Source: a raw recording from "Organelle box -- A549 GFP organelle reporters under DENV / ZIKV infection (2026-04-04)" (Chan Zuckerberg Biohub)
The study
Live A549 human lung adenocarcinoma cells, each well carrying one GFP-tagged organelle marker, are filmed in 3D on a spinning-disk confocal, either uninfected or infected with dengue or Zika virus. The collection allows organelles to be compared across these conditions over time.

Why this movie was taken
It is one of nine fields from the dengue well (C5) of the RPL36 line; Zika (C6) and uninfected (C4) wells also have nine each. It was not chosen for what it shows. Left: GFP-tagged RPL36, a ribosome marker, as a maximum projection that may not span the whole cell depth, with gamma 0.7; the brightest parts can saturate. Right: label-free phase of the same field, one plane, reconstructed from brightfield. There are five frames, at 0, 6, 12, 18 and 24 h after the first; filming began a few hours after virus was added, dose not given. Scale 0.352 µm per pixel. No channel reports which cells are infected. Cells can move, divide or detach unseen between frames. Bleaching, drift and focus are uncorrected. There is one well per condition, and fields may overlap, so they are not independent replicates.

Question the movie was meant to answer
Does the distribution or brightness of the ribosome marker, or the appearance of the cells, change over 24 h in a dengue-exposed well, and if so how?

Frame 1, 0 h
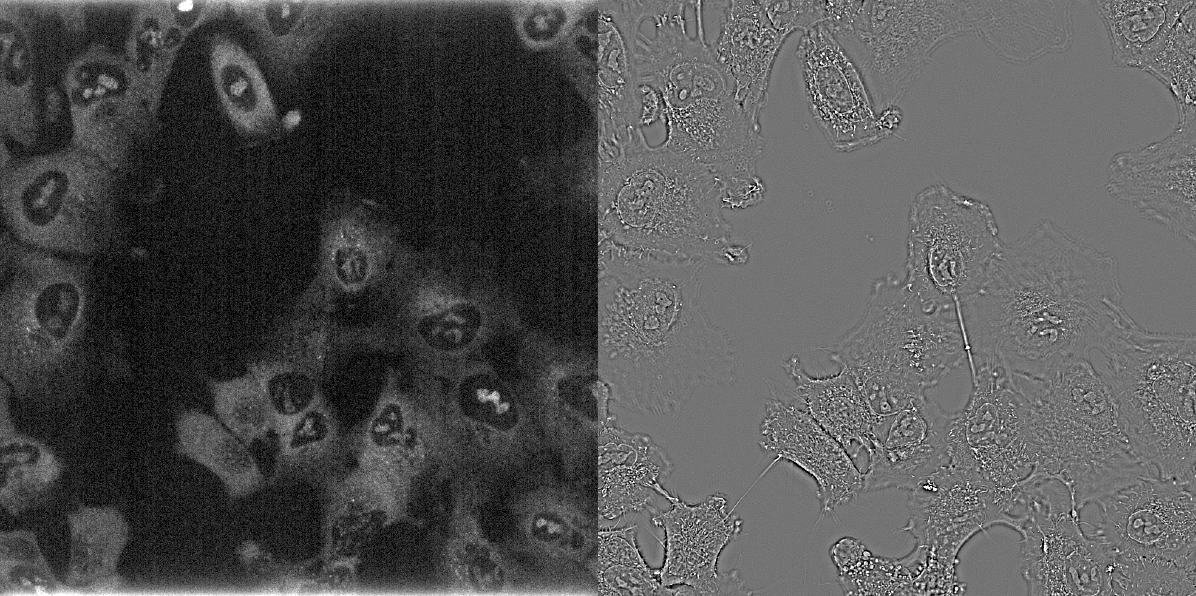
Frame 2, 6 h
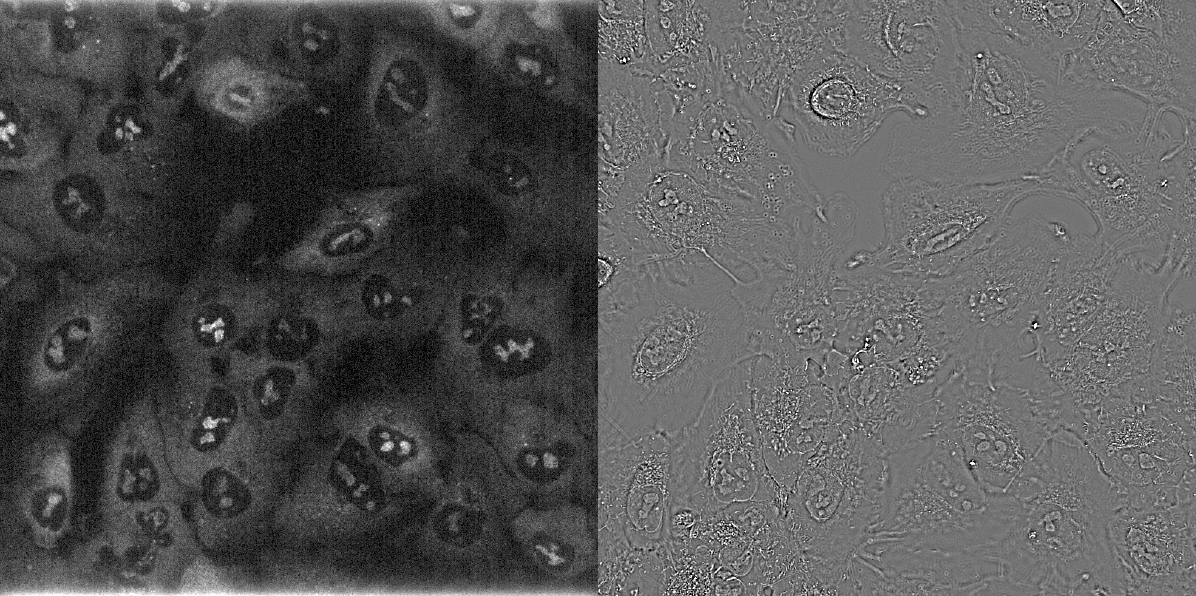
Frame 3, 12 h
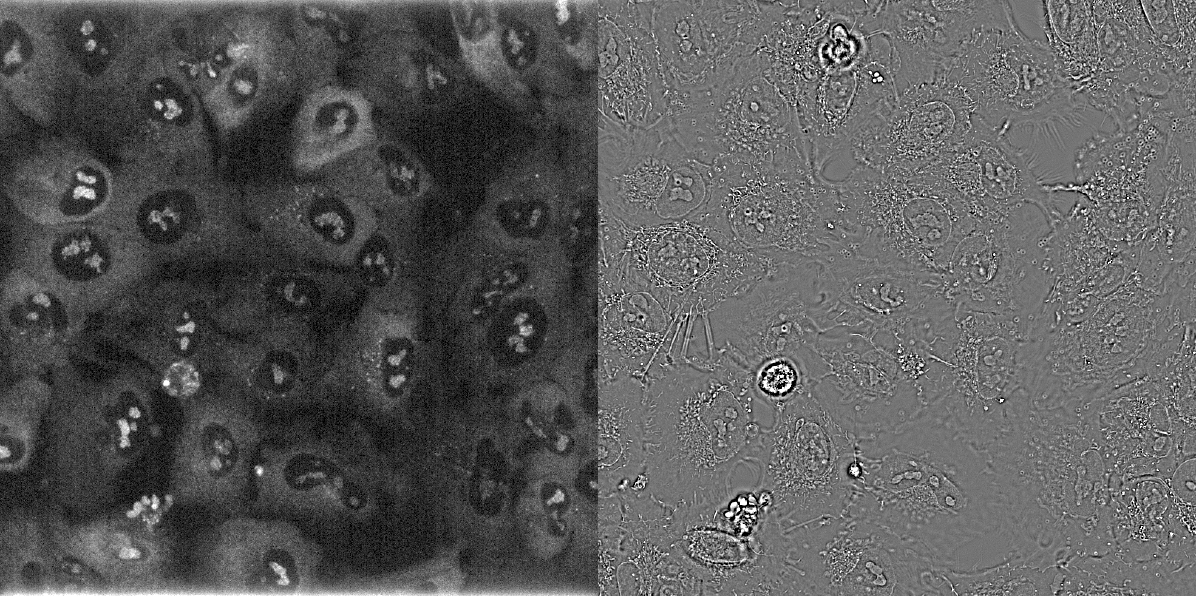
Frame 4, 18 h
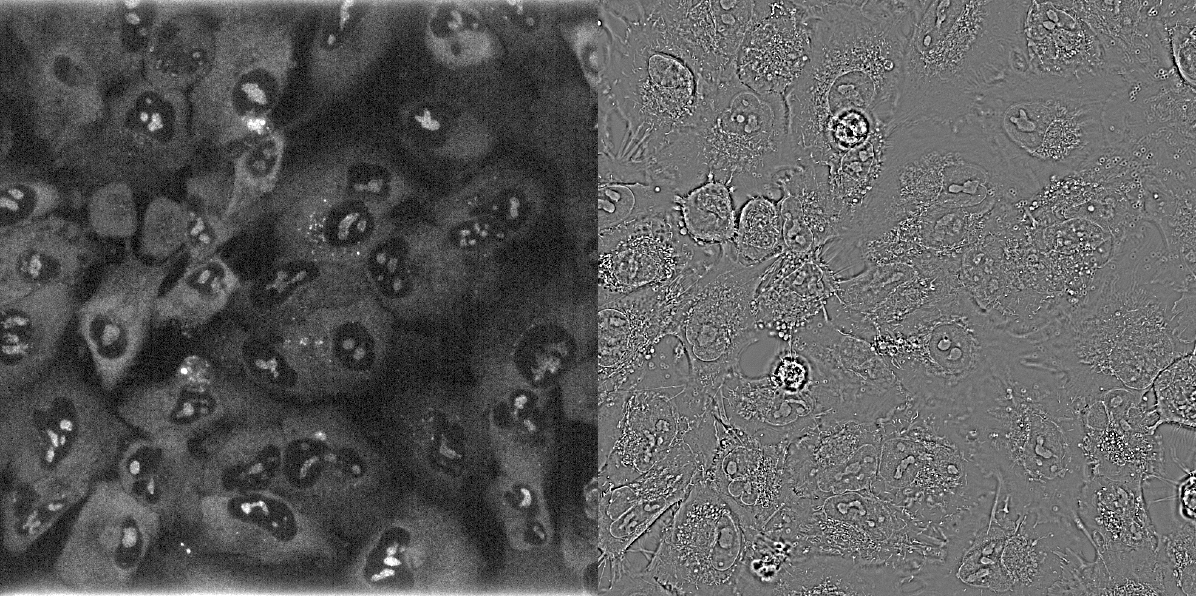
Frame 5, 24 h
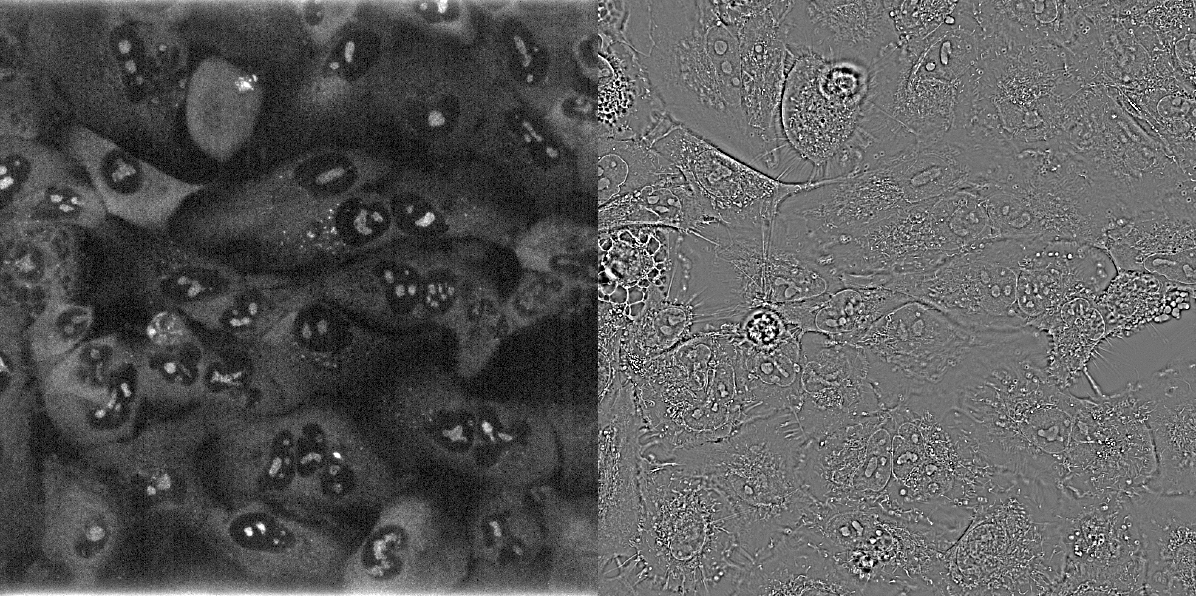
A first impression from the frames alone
Small RPL36-free spaces probably progress to massive vacuolation within 6 h. Seen: at 24 h one edge cell is packed with large round spaces that exclude RPL36, and phase shows a honeycomb of sharp outlines. RPL36 remains in thin cytoplasmic strands and a nucleolus is still present. At 18 h a patch of much smaller RPL36-free spaces lay in about the same place. Known: flaviviruses remodel the ER, and Zika can drive ER-derived vacuolation. Inference: if this is the same cell, its vacuoles grew or fused quickly while it kept its ribosomes, which suits a paraptosis-like or macropinocytic (methuosis-like) process better than apoptosis. Swollen endosomes and stress unrelated to virus are also possible. The link between frames is by position only.

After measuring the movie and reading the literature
Honeycomb-vacuolated cells appear late in dengue and Zika wells
At the last time point five cells with clear bubble-like spaces, plus one with smaller holes, were seen across three dengue fields and one Zika field and none was recognised in two uninfected fields, but whether those cells were infected, and what the bubbles are made from, was not tested.

The tests that would settle cause and mechanism could not be run: no viral antigen, membrane marker, fluid tracer, intermediate frames or blind count over all 27 fields. What follows is therefore a confirmed appearance with an untested cause.

The striking cell is real. At 24 h the cytoplasm of a cell on the left edge of the dengue field is divided into a foam of compartments around a recognisable nucleus and nucleolus. Phase shows dark lumens with bright walls; ribosome signal is low at 7 of 11 lumen centres, and not low at 4. The channels co-vary in the vacuolated zones (r 0.31 and 0.35; largest null 0.17). Lumens are about 3-5 µm. Maximum projection may hide holes but cannot create them; the phase reconstruction can exaggerate rims, but not the matching GFP holes.

The proposed precursor is weaker. At 18 h a cell in nearly the same place has 18 small phase-dark spots, 12 with lowered ribosome signal and 6 without. Neighbours move tens of pixels in six hours and I could not fix the global shift. Growth within one cell is likely, not shown, and rests on one cell. The second edge cell has small phase holes but little ribosome contrast.

Repetition is the new part. At 24 h such cells occur in 4 of 4 virus-well fields (3 dengue, 1 Zika) and 0 of 2 uninfected: five clear cells and one small-holed. Fields within a well are not independent, there is one well per condition, the controls are sparser, and viewing was unblinded. Some uninfected structures, and some early retracting cells with gaps, were not examined closely. My detectors missed most of the known cell's lumens or fired on granules, so no frequency is offered.

A virus-linked late effect is the best-supported cause, at about 60%. Stress, density, debris clearance or a well effect remain. Ribosomes cannot choose between swollen ER and swollen endosomes. The ER (NCLN) and LAMP1 wells of the same experiment could help.

The nearest paper opened is on Zika vacuolation of human myoblasts (PMC7508361); Zika vacuoles in neural progenitors (PMC9555206) and dengue-vacuolated monocytes (PMC8121593) are close, and A549 cells can undergo drug-induced methuosis (PMC9267113). Monel 2017 could not be opened. I found no report for dengue-exposed A549 cells, but searched only open titles and abstracts. The record reports nothing. This is a modest new case of a known kind.

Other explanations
Cause (exclusive alternatives to virus-linked, together 40%): (1) non-viral stress, crowding, or clearance of dead neighbours, about 25%. For: virus fields are denser with many rounded dead cells, vacuolated cells are few, control fields sparser. Against: UN6 was close to confluent at 24 h with none recognised. (2) Well or handling effect or chance, about 12%. For: one well per condition, only two controls. Against: seen in both virus wells. (3) Optical artefact, gaps between cells, or lipid droplets, about 3%. Against: matched holes in two channels, lumens around a nucleus inside one cell, and phase-dark lumens with bright walls (droplets are dense; established optics).
Membrane origin (separate question): ER about 35%; swollen endosome, lysosome or macropinosome about 35% (A549 can undergo drug-induced methuosis, PMC9267113); cannot say about 30%. RPL36 does not discriminate, since cytosolic strands hold ribosomes either way.
Link: 18 h and 24 h cells differ, about 35%.

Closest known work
Nearest that I opened: PMC7508361 (by passages): Zika in human myoblasts gives caspase-independent cytoplasmic vacuolation at 48 h, read as paraptosis. Same: vacuolation after flavivirus exposure. Differs: cell type, virus, fixed EM, infection shown. What is left as new: live, two-channel examples in dengue- and Zika-exposed A549 cells, with ribosome exclusion; it is a description, not a mechanism.
PMC9555206 (by passages): Zika vacuoles in neural progenitors, inhibited by heparin; cites HeLa, fibroblasts and astrocytes. PMC8121593 (by passages): dengue, vacuolated blood mononuclear cells 82.5% against 24.1% mock at 24 h, TNF-alpha-linked; phagocytes. PMC9267113 (by passages): A549 vacuolation and methuosis under Jaspine B, no virus. PMC5470047 (Monel 2017, Zika massive vacuolization and paraptosis-like death): not openable, known only through citations; whether it tests dengue or A549 was not checked.

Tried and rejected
Three automatic vacuole detectors failed the positive control or fired on other things. Ridge-hole: 0 large lumens in the obvious main cell. Loose watershed: found it but also granules, dead cells and uninfected clusters. Strict watershed: only 2 lumens of the main cell, no cluster in any frame. Virus fields scored higher than control in the last two at 24 h, but they also hold more dead cells and granules, so none is used as a count and their zeros are not evidence. Phase cross-correlation for drift was unusable (error 0.26-0.38, implausible shifts); nucleolus-displacement voting was weak. RPL36 on walls (0.20 against region median 0.18) was judged non-diagnostic for ER origin. Folder other10, which I did not open through the tool, was left unused because the five-movie limit was reached.

